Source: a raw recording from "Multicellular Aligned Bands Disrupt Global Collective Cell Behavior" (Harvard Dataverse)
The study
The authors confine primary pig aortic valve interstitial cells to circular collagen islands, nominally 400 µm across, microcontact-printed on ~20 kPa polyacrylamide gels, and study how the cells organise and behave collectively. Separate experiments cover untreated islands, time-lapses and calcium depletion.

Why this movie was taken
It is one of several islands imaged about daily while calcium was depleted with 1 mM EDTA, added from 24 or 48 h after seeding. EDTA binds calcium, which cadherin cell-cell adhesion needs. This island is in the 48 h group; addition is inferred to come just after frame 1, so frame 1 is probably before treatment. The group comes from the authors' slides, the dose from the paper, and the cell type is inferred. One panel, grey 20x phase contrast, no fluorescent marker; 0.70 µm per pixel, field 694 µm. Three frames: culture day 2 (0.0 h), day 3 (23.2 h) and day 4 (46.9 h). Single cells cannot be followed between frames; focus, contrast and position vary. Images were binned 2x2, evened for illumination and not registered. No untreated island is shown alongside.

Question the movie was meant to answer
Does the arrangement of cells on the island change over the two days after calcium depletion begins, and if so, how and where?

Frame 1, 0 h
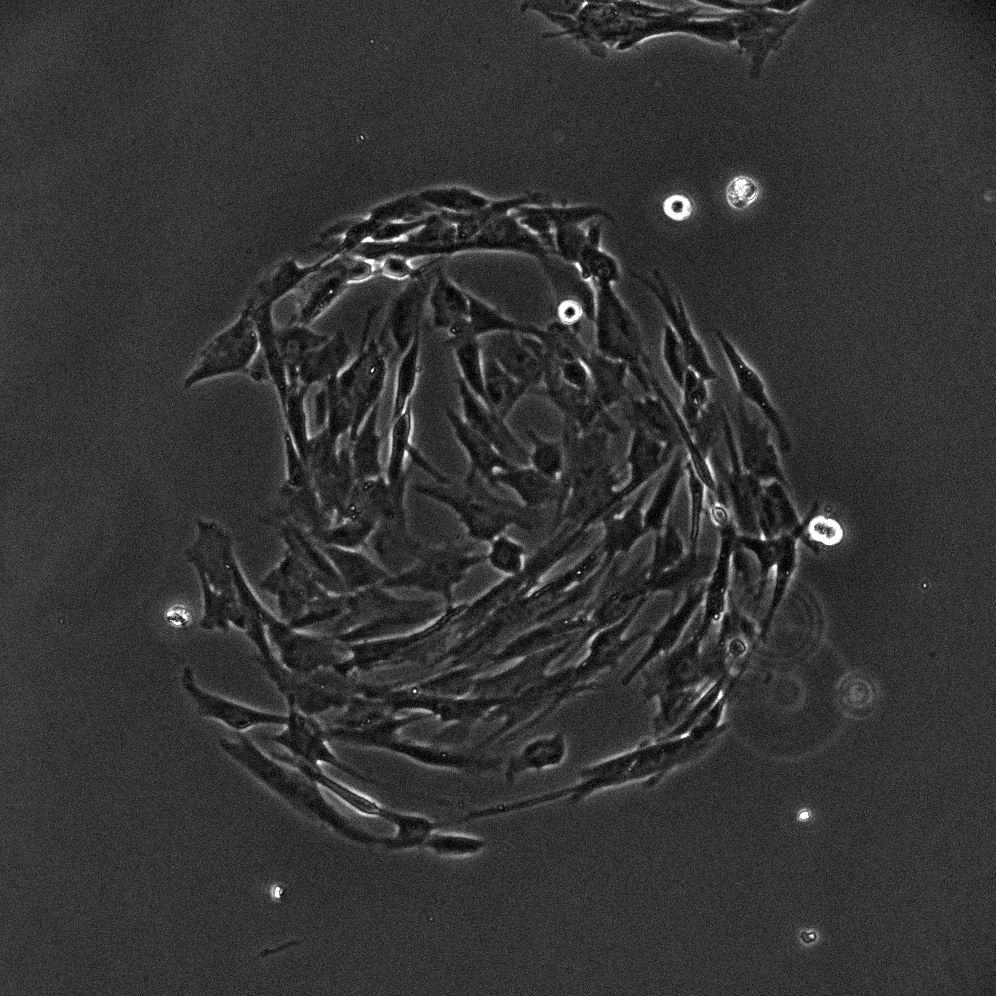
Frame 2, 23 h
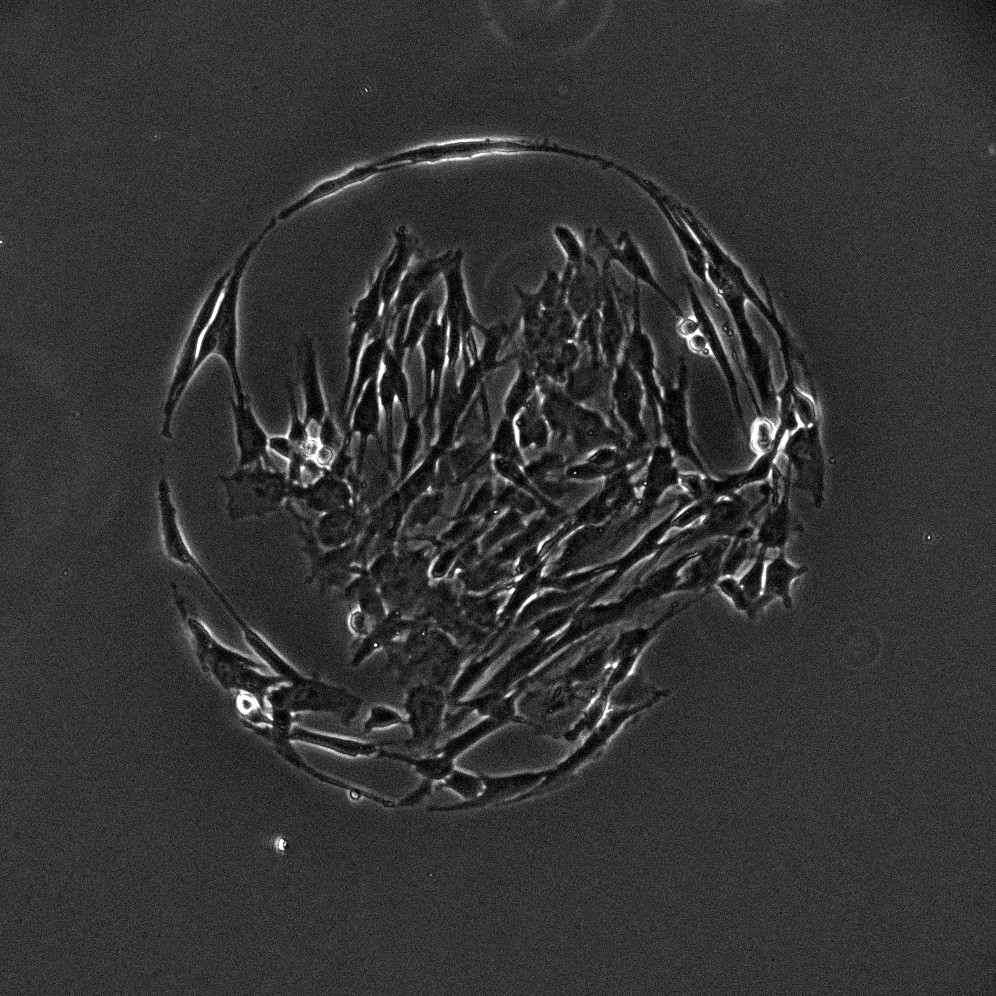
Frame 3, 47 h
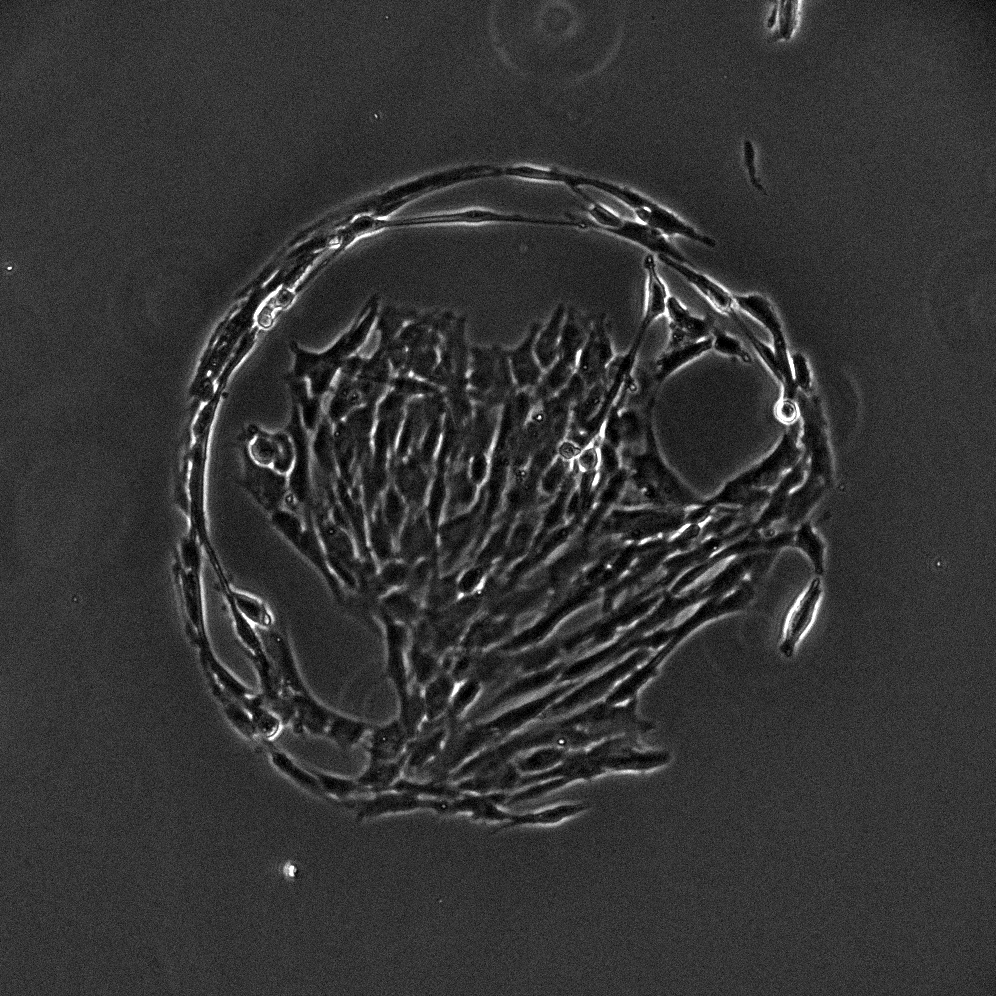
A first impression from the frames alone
The interior changes from a partly concentric arrangement with a mixed centre to one continuous splay fan anchored on the rim. Seen: at 0 h the broad band curves partly around a centre of mixed polygonal cells. At 47 h the band and the outward-pointing cells read as one orientation field. It opens by very roughly 90 degrees from a single hub on the rim, with no obvious mixed core left. Established: spindle cells can behave as a nematic layer, and a circumferential boundary normally forces orientational defects inside. Inference: once much of the interior is freed from the rim, the interior defects may be expelled or merge into one boundary-anchored, half-aster pattern. If so, the diagonal band and the fan are not separate structures. Detachment may not be the cause, because closed sister islands also show fans.

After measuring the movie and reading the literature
Partly concentric cell sheet becomes a one-sided fan
In 1 of 6 islands examined, spindle-shaped heart-valve cells went in two days from a partly ring-like layout with a jumbled middle to a single fan spreading from one point on the edge, but why this happened was not tested.

What could not be tested comes first. There is no hourly imaging, no untreated island and no deliberately detached island, so the cause of the change and EDTA's part in it are open. What is seen is one island, at three times.

Spindle-shaped cells line up with neighbours and along edges. In a disc whose edge cells follow the rim, alignment must break somewhere, usually at two half-integer defects. At 0 h this island fits that: two interior defects are detected and a two-defect disc fits best. At 47 h the cells instead radiate from one hub on the rim. The fit to rays from a single hub rises from 0.30 to 0.60 to 0.83, and cell direction turns over about 72 degrees with no step above 22 degrees. Band and lobe therefore join smoothly, although the band is nearly parallel and, alone, predicts the lobe only moderately (0.66).

Is it just how the tissue is cut out? A half-view of a two-pole disc can look like a fan, so I cut the sister islands with this island's tissue outline in 12 rotations. The fan beat the two-pole model in 3 of 216 cuts, all in one sparse frame; in this island at 47 h it won 12 of 12. Frames are single phase images, without averaging or projection.

Does it repeat? No: 0 of 5 sisters. Two poles fit better in 18 of 18 of their frames at both main settings, 17 of 18 at a third. One sister had this before EDTA; one treated sister stayed concentric. The rise of order in confinement is thus ordinary; ending with one hub is the exception.

The favoured inference, about even odds, is that the exception follows from the sheet's large crescent-shaped separation from the rim. Across it the rim is tangential (0.83) and the facing sheet edge is not (-0.04), and the gap is already wide at 23 h when the two models nearly tie. Several measurements speak against a simple version. Two sisters had more bare area yet stayed two-pole; the island's other inner edges are tangential; the early defects are not where the hub forms; the splay fraction did not change; and the segmented crescent shrank as the fan sharpened. Retraction toward remaining attachments, or coincidence, remains possible. Defects being 'expelled' or 'merged' was not observed.

The source paper could not be opened; its record concerns aligned bands and calcium depletion. The nearest opened work, PMC8767198, covers two-defect discs with intact edges. What is left as new is a single case with a partly freed sheet.

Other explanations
1. Ordinary ordering of a crowded confined spindle-cell sheet, gap incidental (about 0.25). For: sisters also order, ROI14 before EDTA. Against: none of 5 became one-hub.
2. Passive retraction or stretch toward the remaining attachments (about 0.18; may also contribute). For: gap at 23 h, ragged outward-pointing cells. Against: segmented crescent area fell from 16,362 to 10,180 um2 as the fan sharpened, though gap segmentation may contribute.
3. A specific EDTA/cadherin effect on orientation (about 0.05). Against: pre-treatment order in ROI14, concentric treated B1_ROI9; untestable without controls.
4. Artefact of projection, excerpting or processing (about 0.02). The frames are single unaveraged phase images, so no time-averaging or z-projection is involved; binning and shading correction are finer or smoother than the pattern. Excerpting by the tissue mask was tested and rarely mimics it (3 and 8 of 216 cuts).

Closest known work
Nearest, opened: PMC8767198, Miyazako & Nara 2022. Same: spindle cells in a disc, tangential edge, two +1/2 defects; it reviews Duclos et al. 2017 (Nat Phys, not opened), with predicted radius 5^(-1/4), about 0.67R. Differs: intact tangential boundary, two poles. Left as new: one island with a partly freed sheet ending in a one-hub rim fan.
PMC5789434 (opened): theory; confinement-enforced charge splits into 1/2 defects near the boundary, leaving a nearly uniform centre. Differs: molecular liquid crystal, fixed boundary.
PMC10019763 (not opened, abstract): myoblast sheets as contractile active nematics with moving +1/2 defects. Differs: no rim-anchored fan in the abstract.
PMC9637202 (not opened, abstract): active boundary layers; negative defects gather at walls. Differs: not a detached cell sheet.
PMC10334361 (source, could not be opened): aligned bands in these islands.

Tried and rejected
Splay/bend ratio: did not discriminate frames. Raw fine-scale winding counts: many close +/- pairs at gaps and debris; only isolated defects at the coarser scale were trusted. Fully perpendicular anchoring at the free edge: not supported; mean is mixed and other inner edges are tangential. 'Closed sister islands also show the same fan': they are better fitted as two-pole. Masking artefact: tested, not supported. Bare fraction alone as cause: contradicted by ROI11 and ROI12. Source paper: could not be opened.

